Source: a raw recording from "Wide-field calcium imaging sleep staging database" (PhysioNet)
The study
A collection of GCaMP recordings from 12 live mice, taken at 16.81 Hz and scored by the authors in 10 s epochs as wake, NREM sleep, REM sleep or artefact. The database name indicates its use for sleep staging. This is one minute from mouse Ms6.

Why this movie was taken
It is one recording of many, not chosen for what it shows; the minute was picked to hold a change of state if there was one. The authors scored 0-30 s as NREM sleep and 30-60 s as awake; no stimulus is stated. Widefield view of the whole dorsal cortex, front apparently up, one panel. Grey level is processed GCaMP signal: mid-grey baseline, white +1.1%, black -1.1%; outside the brain is black. One contrast is used throughout. Single cells are not resolved. The whole-brain mean appears to have been removed, so shared slow waves are hidden and regions can look opposed. 504 frames cover 0-60 s (about 0.12 s apart), each the mean of 2, enlarged 4-fold. Spatial scale, GCaMP version and genotype are not stated.

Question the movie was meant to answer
How does the spatial pattern of cortical calcium signal vary over this minute, and does it differ between the scored states?

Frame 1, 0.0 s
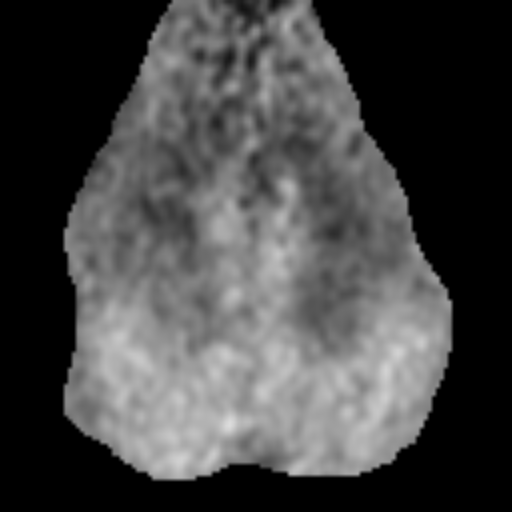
The dorsal cortex of a live mouse fills the view, with frontal and motor areas toward the narrow front, somatosensory areas at the sides, retrosplenial cortex along the rear midline, and visual areas at the back. GCaMP brightens when calcium enters active cells, so each point pools many cell bodies and processes, probably mostly excitatory neurons, though the genotype is not given. Thalamic input, corticocortical fibres and the corpus callosum link these areas and tend to make matching areas of the two hemispheres active together. In NREM sleep, cortical neurons are known to alternate between depolarised up states and silent down states, often as travelling slow waves; on waking, cholinergic and noradrenergic input suppresses this alternation. The recording asks whether regional patterns differ across that change.

The cortex is now in scored NREM sleep. Posterior, presumably visual, cortex and a medial strip are relatively active, while central-lateral territory, probably sensorimotor, is lower in both hemispheres. This near-mirror arrangement fits bilateral coupling. Because the whole-brain mean was removed, the darker areas need not be silent; they may simply be less active than the rest. The fine speckle at the extreme front probably lies over the olfactory bulbs, ahead of frontal cortex, and is likelier to be noise or vessels than cortical activity. One frame cannot reveal a slow wave or identify sleep by itself.

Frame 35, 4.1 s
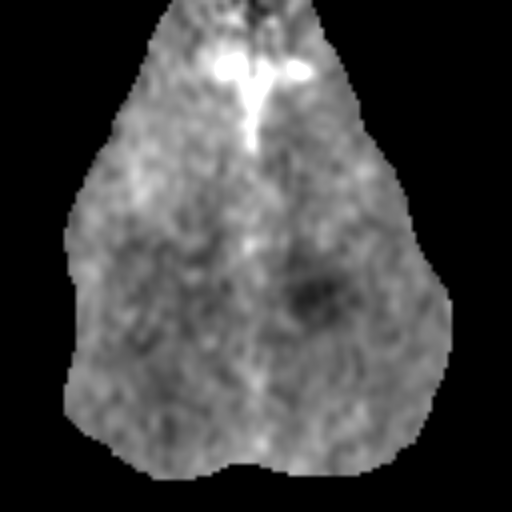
During scored NREM sleep, the balance of activity between front and back cortex keeps shifting. The early posterior predominance fades within about 0.7 s while frontolateral areas become relatively active. By 2.0-2.7 s frontal cortex is lower again, and by 4.1 s the balance has tipped back toward frontolateral cortex. The changes are largely bilateral, though one hemisphere holds a stronger focal low near the somatosensory-parietal region. Regional up and down states passing at different times could produce this, but with the shared signal removed, a travelling slow wave cannot be shown.

The strongest change is probably vascular. From 2.7 s a signal appears at the frontal midline, traces a thin midline line with a side branch by 3.3 s, and becomes an intense T by 4.1 s. This matches the front of the superior sagittal sinus joined by the rostral rhinal veins, which run along the border between the olfactory bulbs and the frontal lobes (PMC4466257); tissue ahead of the T is therefore probably olfactory bulb. Changing blood volume or slight brain movement, incompletely corrected, is likelier than neuronal firing; arousal cannot be inferred from it.

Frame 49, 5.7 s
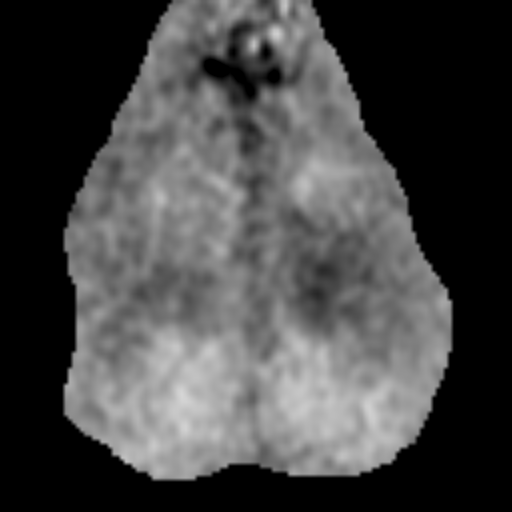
The cortex, still in scored NREM sleep, moves through several regional balances in under two seconds. At 4.3 s parietal and posterior areas of both hemispheres are relatively low. By 4.9 s central-lateral, probably somatosensory, cortex has become relatively active on both sides while posterior cortex stays low. Frontal-motor cortex leads at 5.5 s, more strongly in one hemisphere, and about 0.2 s later posterior, presumably visual, cortex brightens bilaterally while parietal-somatosensory territory is low, resembling the opening pattern. Callosal and shared thalamic input could produce this pairing, with local groups entering up states at different times. The order jumps between regions instead of showing one clear front-to-back wave.

The sinus and its tributaries fade from 4.7 s and reverse sign by 5.1 s, becoming strongly negative by 5.7 s. This swing along the same vessels supports the vascular or movement reading; its sign cannot say whether blood volume rose or fell, since the correction is unknown.

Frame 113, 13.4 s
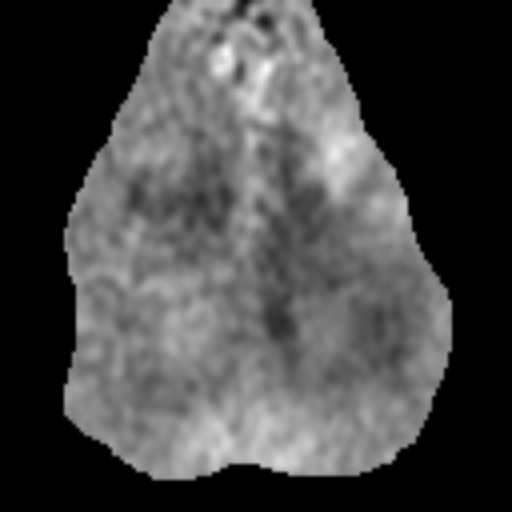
The cortex, still in scored NREM sleep, passes from a nearly even state into frontal predominance and then into a strong medial-lateral split. By 7.0 s the posterior lead has gone and regional contrast is weak; with the shared signal removed, this could be either a common up state or common quiet. At 8.5-8.6 s near-mirror parietal patches activate for only about 0.2 s. Frontal-motor cortex is relatively active in both hemispheres at 9.5 and 10.9 s, while parietal and posterior territory is lower. From about 11.7 to 12.8 s lateral, probably somatosensory, cortex is relatively active on both sides, more strongly in one hemisphere, as medial motor cortex falls; from 12.4 to 13.1 s paired posteromedial areas, probably retrosplenial or medial visual, join in at up to 1%. At 13.4 s medial motor cortex is still low, posteromedial cortex is fading, and one lateral frontal area stays active. Paired regions fit callosal or thalamic coupling of local up and down states, with unequal recruitment of the two sides.

The sinus region turns positive at 8.2 s, negative by 10.9-12.0 s and partly positive again at 13.4 s, consistent with recurring vascular or movement effects rather than a single arousal.

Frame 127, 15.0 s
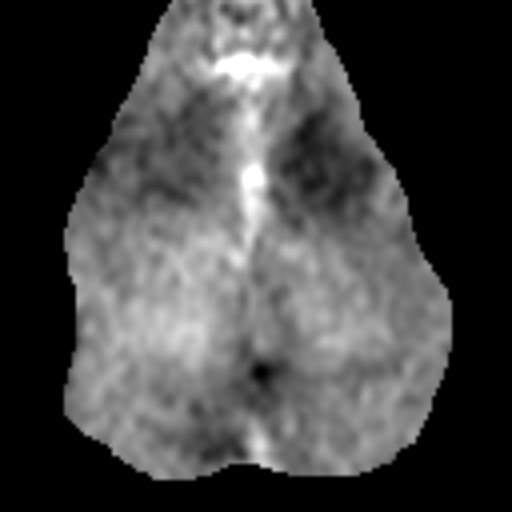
The cortex, still in scored NREM sleep, drops into a frontal low twice within 1.5 s, with a one-sided central-parietal low between. By 13.6 s the lateral frontal focus is gone and frontal-motor cortex is relatively low on both sides, while medial parietal areas are higher. The frontal low eases as central-parietal cortex of one hemisphere falls from 13.7 s, is deepest near 14.1 s and recovers by 14.7 s; its partner stays close to baseline. By 14.8 s frontal-motor cortex is low again bilaterally, and at 15.0 s parietal cortex is relatively active on both sides. Frontal neurons may be entering down states together through callosal or thalamic coupling, but the frontal low is deeper in opposite hemispheres the two times and the central-parietal low barely crosses the midline, so the coupling looks loose. A local down state lasting about a second could explain that one-sided low. A parietal rise alone could also produce the frontal contrast.

The sinus signal jumps to a mid-sinus segment with a side branch at 14.8 s, and the posterior midline turns from positive to negative by 15.0 s. Such speed favours small brain movement or vessel pulsation over the slower blood-volume change suggested earlier.

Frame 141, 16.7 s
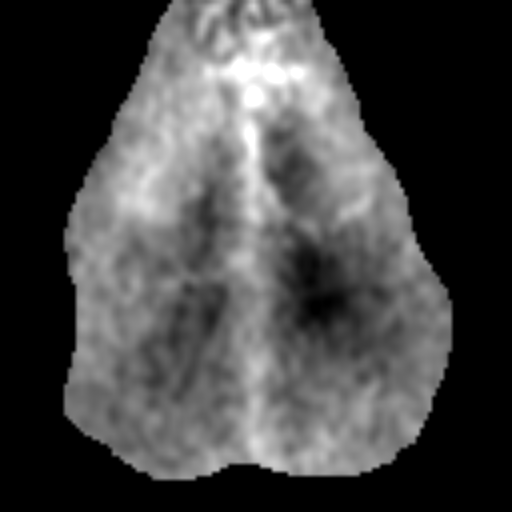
The cortex, still in scored NREM sleep, swings from parietal-led to parietal-low in about 1.5 s. At 15.3 s parietal-somatosensory areas are relatively active in near-mirror patches while frontal cortex stays low; this contrast is almost gone by 15.9 s. At 16.1 s a small medial parietal low appears in the hemisphere that had the deeper frontal low at 15.0 s, and it widens and deepens through 16.7 s. A weaker low joins it across the midline by 16.5 s, and frontolateral cortex is relatively active on both sides by 16.7 s. Because the focus precedes that clear frontal rise, mean removal alone is an unlikely cause. A local down state spreading to neighbouring neurons, with weaker callosal or thalamic recruitment of the partner area, would fit, though a blood-volume contribution remains possible.

The sinus signal weakens, then returns from 16.1 s and runs along most of the midline by 16.7 s. Fine parietal branches appear too, probably vessels, supporting a vascular or movement component.

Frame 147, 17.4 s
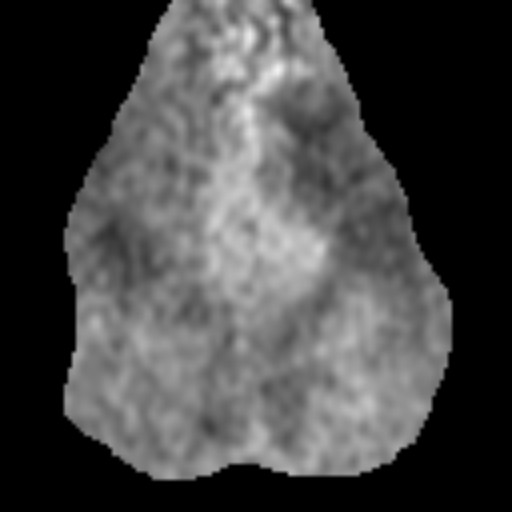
The cortex, still in scored NREM sleep, ends the one-sided parietal low abruptly. The low deepens to its greatest extent at 16.9 s, when medial motor strips on both sides of the midline are also low, then shrinks slightly through 17.2 s. By 17.3 s it has nearly gone, and by 17.4 s medial central-parietal cortex is relatively active on both sides, reaching further laterally in the hemisphere that held the low. Lateral, probably somatosensory, cortex is now lower bilaterally. A local down state of about a second, building gradually and ending as neurons fire together again, would fit this slow-in, fast-out course, because GCaMP rises faster than it decays. The rebound is probably an up state, strongest near the midline.

So sudden a reversal weakens the blood-volume explanation in the last note. However, most of the intense frontal sinus signal collapses in the same step, so brain movement or a shift in the removed mean may have sharpened the change.

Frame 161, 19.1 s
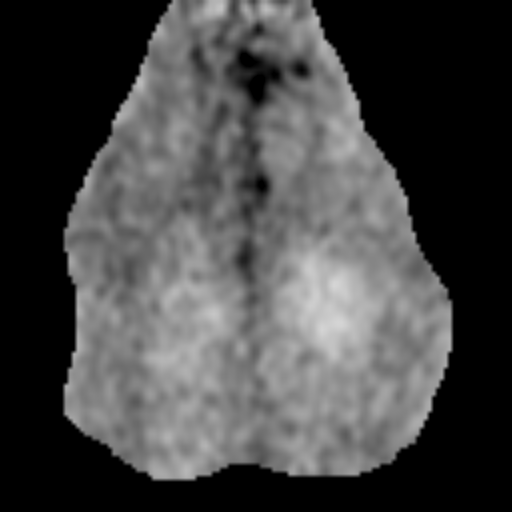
The cortex, still in scored NREM sleep, shows parietal areas switching from low to high on both sides within about 0.6 s. At 17.7 s medial central cortex keeps its relative activity, but parietal-somatosensory cortex behind and beside it drops bilaterally, deepest in the hemisphere that held the previous low. That low is gone by 18.0 s, and by 18.3 s near-mirror bands of activity reach back into parietal cortex, strongest about where the deepest low had been. A down-to-up transition recruiting neurons backward, paired through callosal or thalamic links, would fit, though so brief a shift across a mean-removed map cannot prove a travelling wave. The renewed low means the down state in the last note may have shifted backward, not simply ended.

Regional contrast weakens by 18.5 s; at 19.1 s parietal cortex leads again, mainly in that same hemisphere.

The frontal sinus drops from near baseline to strongly negative in about 0.1 s at 18.0-18.1 s, just as parietal cortex recovers; the midline behind it becomes more negative over the following second. The sudden step suggests movement or a shift in the removed mean, while the slower spread leaves room for blood-volume change.

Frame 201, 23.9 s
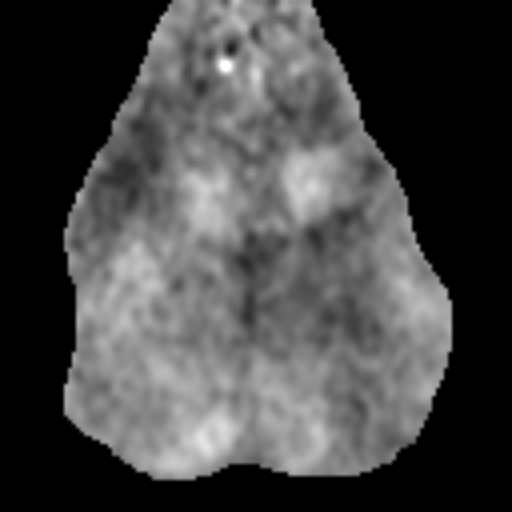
The cortex, still in scored NREM sleep, does not hold one balance but pulses repeatedly between posterior and frontal predominance. Posterior and parietal areas lead, with frontal-motor cortex low on both sides, at about 19.8, 20.7, 21.2, 21.7 and 22.4 s; the contrast weakens or reverses between most of these pulses. The strongest comes at 21.6-21.8 s, when bilateral frontal cortex is deeply low and medial and posterior cortex high. Pulses 0.4-1 s apart fall within the delta range, where NREM up and down states alternate, so groups of neurons at the front and back may be passing through these states out of step. In mice, strong delta activity under anaesthesia likewise sets front against back cortex (PMC5648115).

At 23.0 s activity concentrates near the parietal site that was high at 19.1 s. By 23.9 s that site is low, while paired central patches, probably sensorimotor, are active in near-mirror positions, as callosal or thalamic co-activation would produce.

The sinus is strongly negative during the largest posterior pulses and at 22.3 s, then largely fades by 23.9 s. It stays negative while cortical contrast pulses, so its vascular or movement signal does not simply track the cortical pattern.

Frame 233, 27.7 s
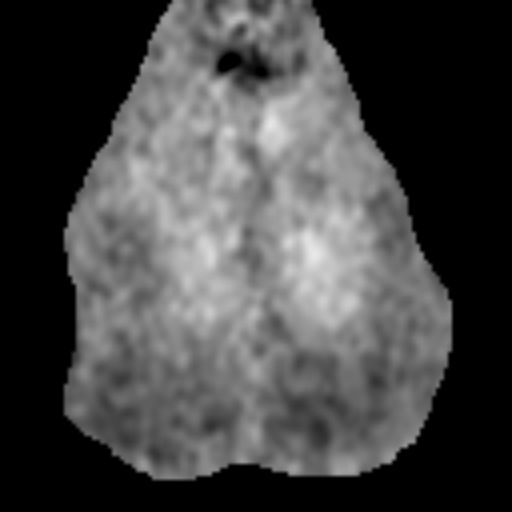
The cortex, still in scored NREM sleep, swings at the front, passes through a low-contrast spell, and then shows a parietal rise. Frontal cortex is relatively low on both sides at 24.5 s as the central pair fades, but by 24.9-25.0 s medial frontal cortex is high in both hemispheres. From 25.2 to 26.4 s regional differences are weaker, with a small frontal low at 25.8 s and a faint return of the central pair; mean removal leaves shared activity and shared quiet indistinguishable here. At 27.1 s parietal cortex dips for only about 0.1 s, mainly in the hemisphere that held the earlier lows, then hovers near or slightly below baseline. By 27.6-27.7 s medial central-parietal cortex is active on both sides, strongest about where the dip had been, while posterior, presumably visual, cortex is low.

The final rise resembles those near 17 and 18 s and fits a callosally or thalamically paired up state. The dip before it is too brief to count as another clear down state, although this site again varies more than its neighbours.

The frontal sinus region turns from positive to strongly negative by 27.7 s, so vascular or movement effects may contribute; arousal is not established.

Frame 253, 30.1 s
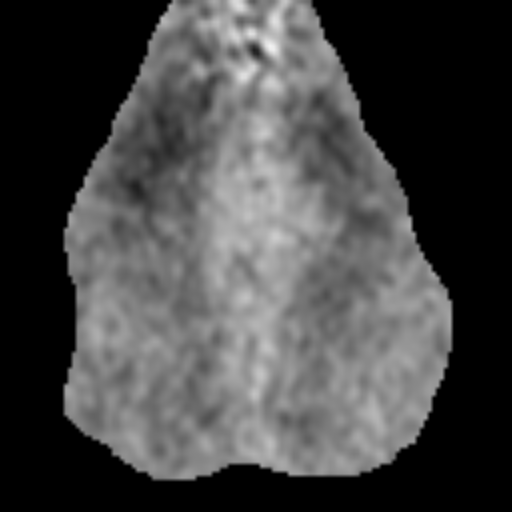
The cortex crosses into the first epoch scored awake with its two hemispheres still changing largely as a pair. By 28.0 s the medial central-parietal activity has given way to frontolateral activity on both sides, strongest at 28.5 s. At 28.9 s relative activity lies in medial motor strips, while paired parietal spots are low, deeper in the hemisphere that held the earlier lows. Contrast nearly vanishes at 29.2 s, then the motor-high, parietal-low pattern returns at 29.7 s. Repeated up-down alternation in local networks, paired through callosal or thalamic links, would fit and supports the idea that this parietal site is prone to down states.

At 30.1 s frontolateral cortex is low bilaterally and a medial strip is relatively active. This could be an arousal-related change, but similar frontal lows occurred during NREM, and 10 s scoring does not fix the moment of waking.

The negative sinus signal disappears between 28.9 and 29.2 s, again too abruptly for blood volume alone, so slight movement is likely.

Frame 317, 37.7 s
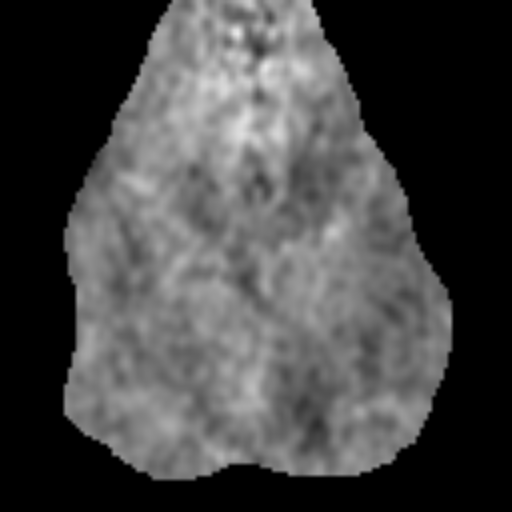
Cortex scored awake at first keeps switching regionally as it did in NREM, then becomes calmer. At 31.0-31.3 s parietal cortex is low on both sides, deeper in the hemisphere of the earlier lows; by 31.5 s it is relatively active bilaterally, and by 32.1 s low again on one side. Frontal cortex is lower at 32.5-32.9 s, and parietal cortex rises on both sides at 33.9-34.1 s. A one-sided parietal low accompanies frontal activity at 35.0-35.3 s, and by 36.4 s the frontal-low, parietal-high balance returns. Callosal or thalamic coupling would explain the pairing.

Regional fluctuations at 0.8-2.5 Hz stay at NREM strength until about 35 s, then fall to less than half over the next five seconds. In mice, cortical delta activity drops when an animal wakes from NREM sleep (PMC7758068), so lingering up-down alternation followed by fuller waking near 35 s is plausible, although 10 s scoring cannot fix the moment.

At 37.7 s the pattern breaks into patches, with medial frontal cortex relatively active and a one-sided posterior low. Fine vessel-like lines appear across the cortex, and the sinus has repeatedly reversed sign, suggesting movement or vascular change, perhaps accompanying wakefulness.

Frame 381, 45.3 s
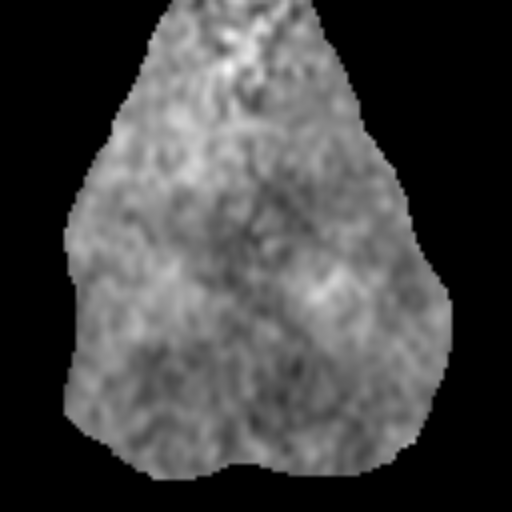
Cortex scored awake returns repeatedly to one arrangement, medial central cortex low and parietal cortex higher on both sides, but strong events interrupt it. The balance holds at 39.0-39.8 s. From 40.2 to 41.2 s medial frontal cortex leads and posterior, presumably visual, cortex is low, more deeply in one hemisphere; the earlier pattern is back by 41.5 s.

At 42.9 s the whole sagittal sinus and one lateral brain margin brighten for about 0.1 s, as a sudden jerk of the brain would cause. In the next 0.1 s one hemisphere's parietal cortex jumps from 0.1 to 1.1%, with a much weaker partner, then declines over about 0.7 s. This broad area is not vessel-shaped and outlasts the flash, so neurons there probably fired together. A body movement with sensory feedback to hindlimb or trunk somatosensory cortex could explain both, but no behaviour is recorded and movement may inflate the peak.

The paired medial low is clear again by 44.0 s, and at 45.3 s near-mirror parietal patches stand between medial central and posterior lows. Low sensorimotor engagement during quiet wakefulness may underlie the recurrence, with callosal or thalamic links pairing the sides.

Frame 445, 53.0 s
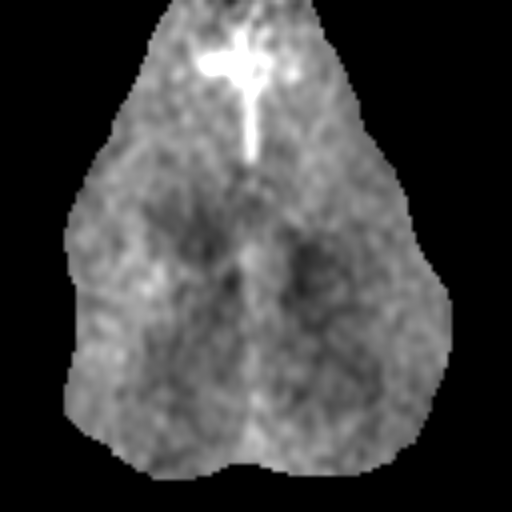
Cortex scored awake builds parietal activation twice and then reverses it. Parietal areas are relatively active on both sides at 46-47 s, then fade by 47.8 s as paired medial central areas, probably sensorimotor, become low. After a brief one-sided parietal flicker at 49.1 s, frontolateral cortex becomes active in both hemispheres from 49.3 to 50.0 s while posterior cortex is low. At 50.1-50.5 s one hemisphere's parietal cortex surges to nearly 1%. Its partner starts rising within the same 0.1-0.2 s but more weakly, and reaches a comparable level by 51.4-51.7 s, when frontal-motor cortex is low. Near-simultaneous onset with unequal strength fits shared thalamic or other common drive; a callosal contribution is possible, but a one-sided start with late recruitment is not shown. By 53.0-53.1 s central-parietal cortex is low bilaterally, deepest just medial to the first focus.

Active sensorimotor processing or lingering up-down alternation could drive this. Medial central cortex recovers between its lows, so its low engagement is recurrent rather than continuous.

The frontal sinus is negative at 50.5 s but positive at 51.7 s, while parietal activity stays high, so its vascular or movement signal alone is unlikely to explain the parietal activation.

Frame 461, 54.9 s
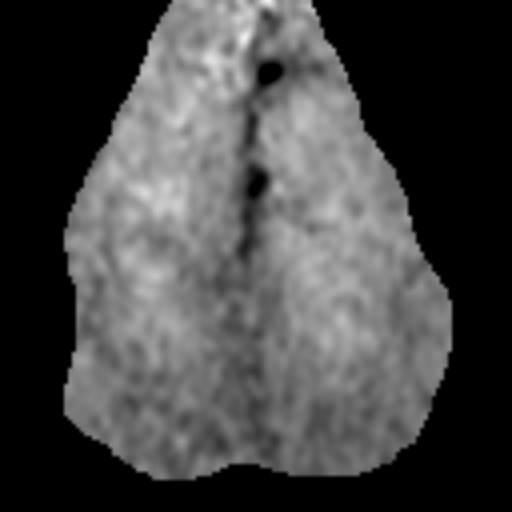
Cortex scored awake releases its bilateral central-parietal low unevenly, then shifts toward frontal predominance. The hemisphere with the deepest low recovers by 53.3 s, while its partner keeps a shallower medial central-parietal low through 53.9 s. At 54.0 s the medial parietal low briefly returns on both sides, deeper again in the first hemisphere. Recovery from a possible shared quiet phase therefore seems to be set partly by local circuits, despite callosal or thalamic pairing, and is not a single clean release. By 54.3-54.5 s frontolateral cortex is relatively active on both sides and posterior, presumably visual, cortex is low. By 54.9 s this contrast has weakened, with slight parietal activity in both hemispheres. Changing sensorimotor engagement or residual up-down alternation could drive this, and mean removal leaves absolute activity unknown.

The sinus signal turns from positive to negative over about two seconds, slower than earlier jumps, so blood-volume change is plausible. Yet positive and negative patches lie side by side at 53.9-54.3 s, as expected if the vessels shifted slightly or the two tributary arms filled differently, so both may contribute.

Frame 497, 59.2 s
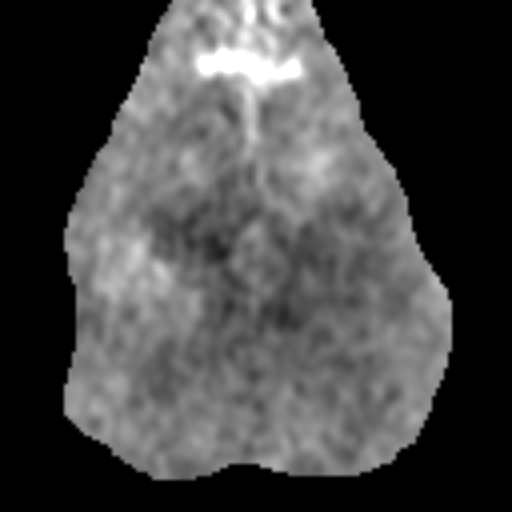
Cortex scored awake hands relative activity from frontal to parietal areas over about two seconds, then loses much of the parietal activity. Frontal-motor areas lead on both sides at 55.6 s while posterior, presumably visual, cortex is low. One hemisphere keeps its frontal activity as parietal cortex rises bilaterally from 57.0 s. At 57.4 s a lateral brain margin flashes for about 0.1 s, probably a small movement, and that hemisphere's already active parietal patch then climbs to about 1% by 57.9 s, so sensory feedback may have added to it. By 59.2 s medial central cortex is low on both sides and parietal cortex is low in that same hemisphere, while a lateral, probably somatosensory, patch stays active opposite. In mice, slow waves usually cross the cortex in a fraction of a second, so the two-second handover is more likely successive regional engagement. Callosal or thalamic links would explain the loose pairing.

The sinus and a draining branch stay negative through 58.3 s while cortical activity moves, so they do not drive that handover. Their abrupt positive flip by 58.7-58.9 s accompanies the parietal drop, which movement may have exaggerated. Regional fluctuations at 0.8-2.5 Hz remain at little more than half their NREM strength, a difference the eye easily misses.

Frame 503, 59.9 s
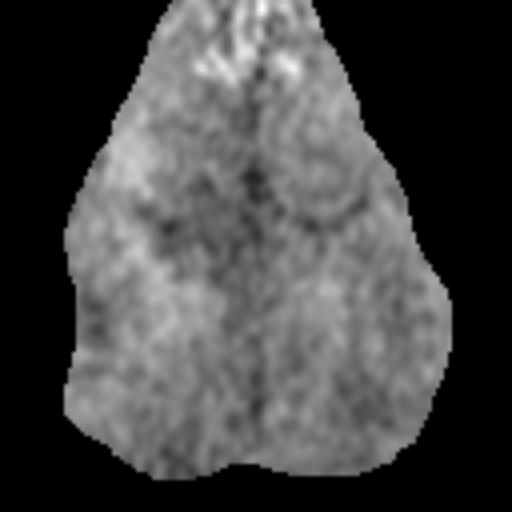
Cortex scored awake ends the minute in its recurring pattern, with medial central cortex, probably sensorimotor, low and parietal cortex relatively active. The medial central low, deeper in one hemisphere, is present throughout, easing only briefly at 59.4 s, when posterior, presumably visual, cortex is a little low. What changes is parietal cortex: the side that had fallen returns to baseline by 59.4-59.5 s and becomes active by 59.8 s, matching its partner, which had stayed near or slightly above baseline. The near-mirror patches soften by 59.9 s. Parietal neurons on one side probably resume firing with their partners through callosal or thalamic links while neighbouring sensorimotor networks stay quieter, though mean removal could deepen that contrast.

This recovery takes about half a second, so slower regional engagement cannot be the whole account and some brief local alternation persists in wake. Parietal cortex recovers while the sinus stays positive, so movement alone is unlikely to explain its earlier drop. The midline's later turn to negative probably reflects vessels or movement.

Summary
Cortical areas linked by thalamic input, corticocortical fibres and the corpus callosum trade relative activity over fractions of a second to seconds, usually as left-right pairs. During scored NREM sleep (0-30 s), posterior cortex led at 0.0 s, and frontal-motor cortex fell on both sides by 15.0 s as parietal cortex rose. One hemisphere's parietal cortex built a low from 16.1 s that reversed abruptly at 17.3-17.4 s, and a second low-to-high switch followed at 17.7-18.3 s. Between 19.8 and 22.4 s posterior predominance came in pulses 0.4-1 s apart. Local down and up states would fit. After 30 s, scored awake, these faster fluctuations continued to about 35 s and then weakened. Medial central cortex was repeatedly low with parietal cortex higher (39.0-39.8, 41.5, 44.0-45.3, 59.8 s). A jerk-like flash at 42.9 s preceded a strong, mainly one-sided parietal activation, and a bilateral but unequal parietal activation at 50.1-51.7 s reversed by 53.0 s. The frontal sinus often changed sign, probably from movement or blood volume. Mean removal hides whether the whole cortex was active or quiet.

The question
The spatial pattern clearly varies: regional leads shift among frontal-motor, central, parietal and posterior cortex, mostly bilaterally. In this minute the states also differ in two ways. Regional fluctuations at 0.8-2.5 Hz were about 43% weaker in scored wake than in NREM, most of the fall coming near 35 s, not at 30 s. The arrangement with parietal above both medial central and posterior cortex occupied 7-18% of each NREM epoch but 32, 71 and 52% of the three wake epochs. Two other recordings of this mouse lean the same way in most epochs; recordings from two other mice show no clear delta difference. Reduced delta fits waking, as seen in mice leaving NREM sleep or anaesthesia (PMC7758068, PMC5648115). The difference is one of degree: frontal and parietal swings occur in both states, shared slow waves are removed with the mean, and one transition, 10 s scoring and vessel signals limit the claim.

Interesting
1. One hemisphere's parietal site varied more than its surroundings, with deep lows (16.1-17.3, 17.7, 29.7, 53.1 s) and strong highs (43.1, 50.5, 57.9 s). It may alternate locally between down and up states in sleep and receive strong sensory or motor drive in wake. Confidence is high for the variability, low for the cause. Bilateral parietal electrodes with imaging, over many bouts, could test this.

2. A one-frame flash of the sinus and brain margin at 42.9 s was followed within about 0.1 s by a 1.1% parietal activation that declined over about 0.7 s; a weaker margin flash at 57.4 s preceded growth of activity already present there. Movement with sensory feedback would fit. Confidence is moderate for a movement, low for feedback. Body video or EMG, with a calcium-insensitive control, would test it.

3. Matching parietal areas fluctuated together with no measurable lag at 0.12 s resolution in either state, even when one side was stronger (50.1-51.7 s). Shared drive or fast callosal coupling is likelier than slow recruitment. Confidence is moderate. Callosal or thalamic silencing would separate these.

